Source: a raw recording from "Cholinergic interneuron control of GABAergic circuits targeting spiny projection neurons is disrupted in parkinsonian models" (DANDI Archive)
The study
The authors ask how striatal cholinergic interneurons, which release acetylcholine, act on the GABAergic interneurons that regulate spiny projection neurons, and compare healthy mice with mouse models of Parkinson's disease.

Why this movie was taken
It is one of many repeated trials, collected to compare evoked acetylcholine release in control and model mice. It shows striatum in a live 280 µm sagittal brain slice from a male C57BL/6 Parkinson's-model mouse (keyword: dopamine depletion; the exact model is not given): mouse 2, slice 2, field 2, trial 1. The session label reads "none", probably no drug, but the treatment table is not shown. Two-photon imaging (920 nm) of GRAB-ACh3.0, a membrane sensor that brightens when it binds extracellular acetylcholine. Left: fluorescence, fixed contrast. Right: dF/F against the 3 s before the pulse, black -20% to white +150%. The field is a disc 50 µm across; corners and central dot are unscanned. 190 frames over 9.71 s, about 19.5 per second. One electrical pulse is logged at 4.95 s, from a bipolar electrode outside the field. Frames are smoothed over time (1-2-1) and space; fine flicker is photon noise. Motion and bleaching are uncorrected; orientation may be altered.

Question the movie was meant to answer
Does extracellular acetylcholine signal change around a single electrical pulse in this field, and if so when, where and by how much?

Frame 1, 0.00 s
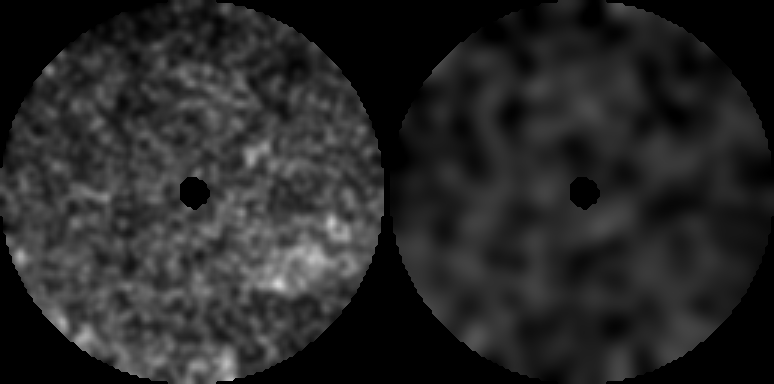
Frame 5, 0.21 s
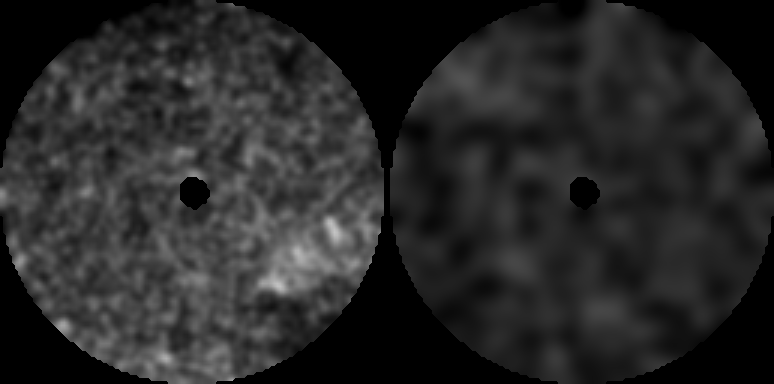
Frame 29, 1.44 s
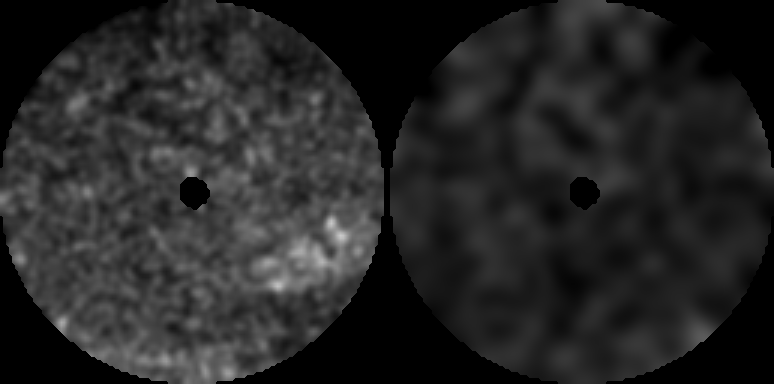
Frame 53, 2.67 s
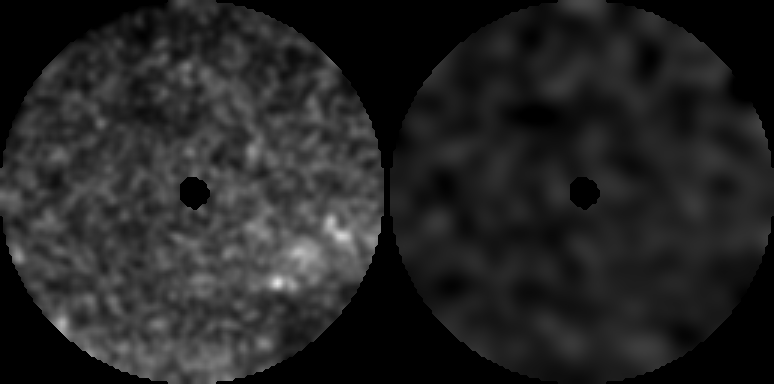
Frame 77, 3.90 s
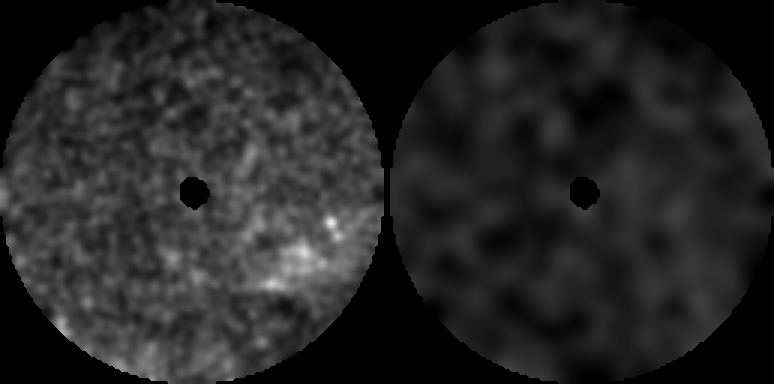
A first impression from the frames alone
Local acetylcholine transient about 2.6 s before the pulse. The notes record a rise to about 20% (brightest part near 40%) over about 15 µm of neuropil at about 2.3 s, fading in place to about 12% at 2.47 s and 5% at 2.52 s; a faint raised area is still visible at that rim at 2.47 s. It rises fast, decays more slowly and stays in one place, unlike the other pre-pulse mottling. Cholinergic interneurons fire spontaneously in slices, so local release from one axon arbor or a varicosity cluster is plausible (inference). It is a single event at an edge.

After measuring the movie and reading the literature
A spontaneous local acetylcholine burst before the pulse
In one of six movies of striatal slices, about 2.6 seconds before any stimulation, a patch of tissue reaching about 10 micrometres in from the edge of the view briefly lit up with an acetylcholine sensor and faded within a few tenths of a second, most likely because nearby cholinergic nerve fibres released transmitter on their own, although no drug test was available to prove it.

No blocker, TTX or repeat trial of this field was available, so the cause is inferred. The event itself is clear: one, in 1 of 6 movies.

Striatal cholinergic interneurons fire on their own in slices, so some acetylcholine should escape without stimulation. At about 2.32 s, 2.6 s before the pulse, the right rim brightens within one frame. The rise is 75-79% in the outermost 2.3 um, 22-30% at 2-7 um, 13-16% at 7-9 um, and absent beyond about 12 um; the far field changes by no more than 2.3%. It decays with a time constant of 0.146 s, 95% range 0.073-0.203. At this site no other of 129 windows exceeded 11.7%, against 38.1%.

Could processing have made it? The three-frame average blurs one bad frame into three, but that fits worse. The right panel's spatial smoothing and baseline cannot explain it, since the left panel shows it with a different, narrower filter. The spiral scan would turn a glitch into an arc. The circular crop does hide the centre, so size and source are uncertain. Raw frames were not available.

The best explanation is spontaneous release from axons at or just outside the rim, about 75%. A reach of 5-10 um exceeds the published ~1 um spread of single sites, suggesting several sites acting together. One neuron or many cannot be told.

Measurements against this reading: the patch shifts 0.29 px during the event, 2 SD, though equal shifts occur at other times. The rise does not follow resting sensor brightness, as the evoked one does. At fine scale it barely exceeds the next candidate (z 7.8 against 7.5). Rims of two other movies reach 26-32%, but those are much dimmer and swing equally low. The suggestion that it decays faster than evoked release is weak: 0 of 24 evoked sectors were as fast, but ranges overlap.

None of the five other movies shows a clear match; injected copies exceeded natural excursions in about 31 of 40 attempts. One event says nothing about dopamine loss, and low evoked dF/F at the site is shared by its neighbours.

The source passages searched report only evoked release. PMC10611775 evoked release from single interneurons in slices with this sensor and saw spontaneous dopamine events. What remains is one unprompted acetylcholine event: a new case of an expected phenomenon, not found in eight limited searches. If such events persist with the sensor blocked, this explanation is wrong.

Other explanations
1. Photon noise or one bad frame: <2%. Against: 38.1% against at most 11.7% in 129 same-site windows; impulse fit worse. For: the fine-scale z is barely above the next candidate (7.8 against 7.5).
2. Scan or detector glitch: <2%. Against: in a spiral scan a brief glitch gives an arc or ring; this is a compact patch crossing many turns over several frames.
3. Tissue motion or focus change: about 6%. For: a -0.29 px patch shift during the event, 2 SD, and no sensor texture in the rise (partial slope 0.006, null SD 0.088), though a local gradient can itself bias the shift estimate. Against: 0.11 um is small beside a diffuse 20-79% rise; shifts as large occur at other times without a transient. Axial movement at the rim is not excluded.
4. Drifting debris: about 3%. Against: no travel, abrupt onset.
5. Sensor or tissue fluorescence change without acetylcholine (pH, active cell): about 10%. Not testable here.
6. Accidental early stimulation: about 2%. Against: the logged pulse lit the whole field.
Sub-case of the favoured reading: the edge of a larger event or wave mostly outside the field, about 30% of it. No inward delay was resolved.

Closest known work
Nearest: PMC10611775 (opened, passages). In mouse striatal slices, driving one cholinergic interneuron every 5 s reliably released ACh seen with GRAB-ACh3.0 (its Supplementary Fig. 2b, cited in text, not seen); spontaneous local dopamine events were also seen; ACh waves were imaged in vivo. Same: sensor, tissue, slice imaging, local release. Differs: its slice ACh release was evoked, its spontaneous slice events were dopamine. Left as new: one unprompted local ACh event in a slice from a Parkinson's-model mouse.

PMC8878708 (opened, passages): review and model; interneurons fire on their own in slices, ACh is short-range, and no extensive study of the space-time profile existed then.

PMC7850973 (opened, passages): ACh spread constants of ~0.75-0.88 um at single sites; evoked, other cells.

PMC13320840 (source, opened, passages): same recordings, evoked release only.

PMC13174615, PMC12711930, PMC11616140: abstracts only, in vivo ACh or ACh-dependent dopamine; not opened.

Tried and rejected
- Travelling wave: onsets from 0 to 7 um agree within about 10 ms; the 7.0-9.4 um band is slightly earlier; beyond 9 um fits are uninformative.
- Clearly faster decay than evoked: weakened, the ranges overlap. The fit SE of 0.016 s in a check ignores correlated noise.
- Rise proportional to resting sensor brightness: slope 0.006, null SD 0.088, evoked 0.226 nearby; not decisive and does not favour release.
- Depression of the later evoked response: neighbouring sectors equally low.
- More events in other movies: candidates matched by negative excursions.
- The half-maximum outline in a check was chosen on the event, so its 50% amplitude is biased upward; the distance bands share a smaller bias.
- Injection in the main movie mostly returned the real event, so recovery is quoted for the other five.
- A first sub-pixel shift test stopped with a software error; it was replaced in a check.

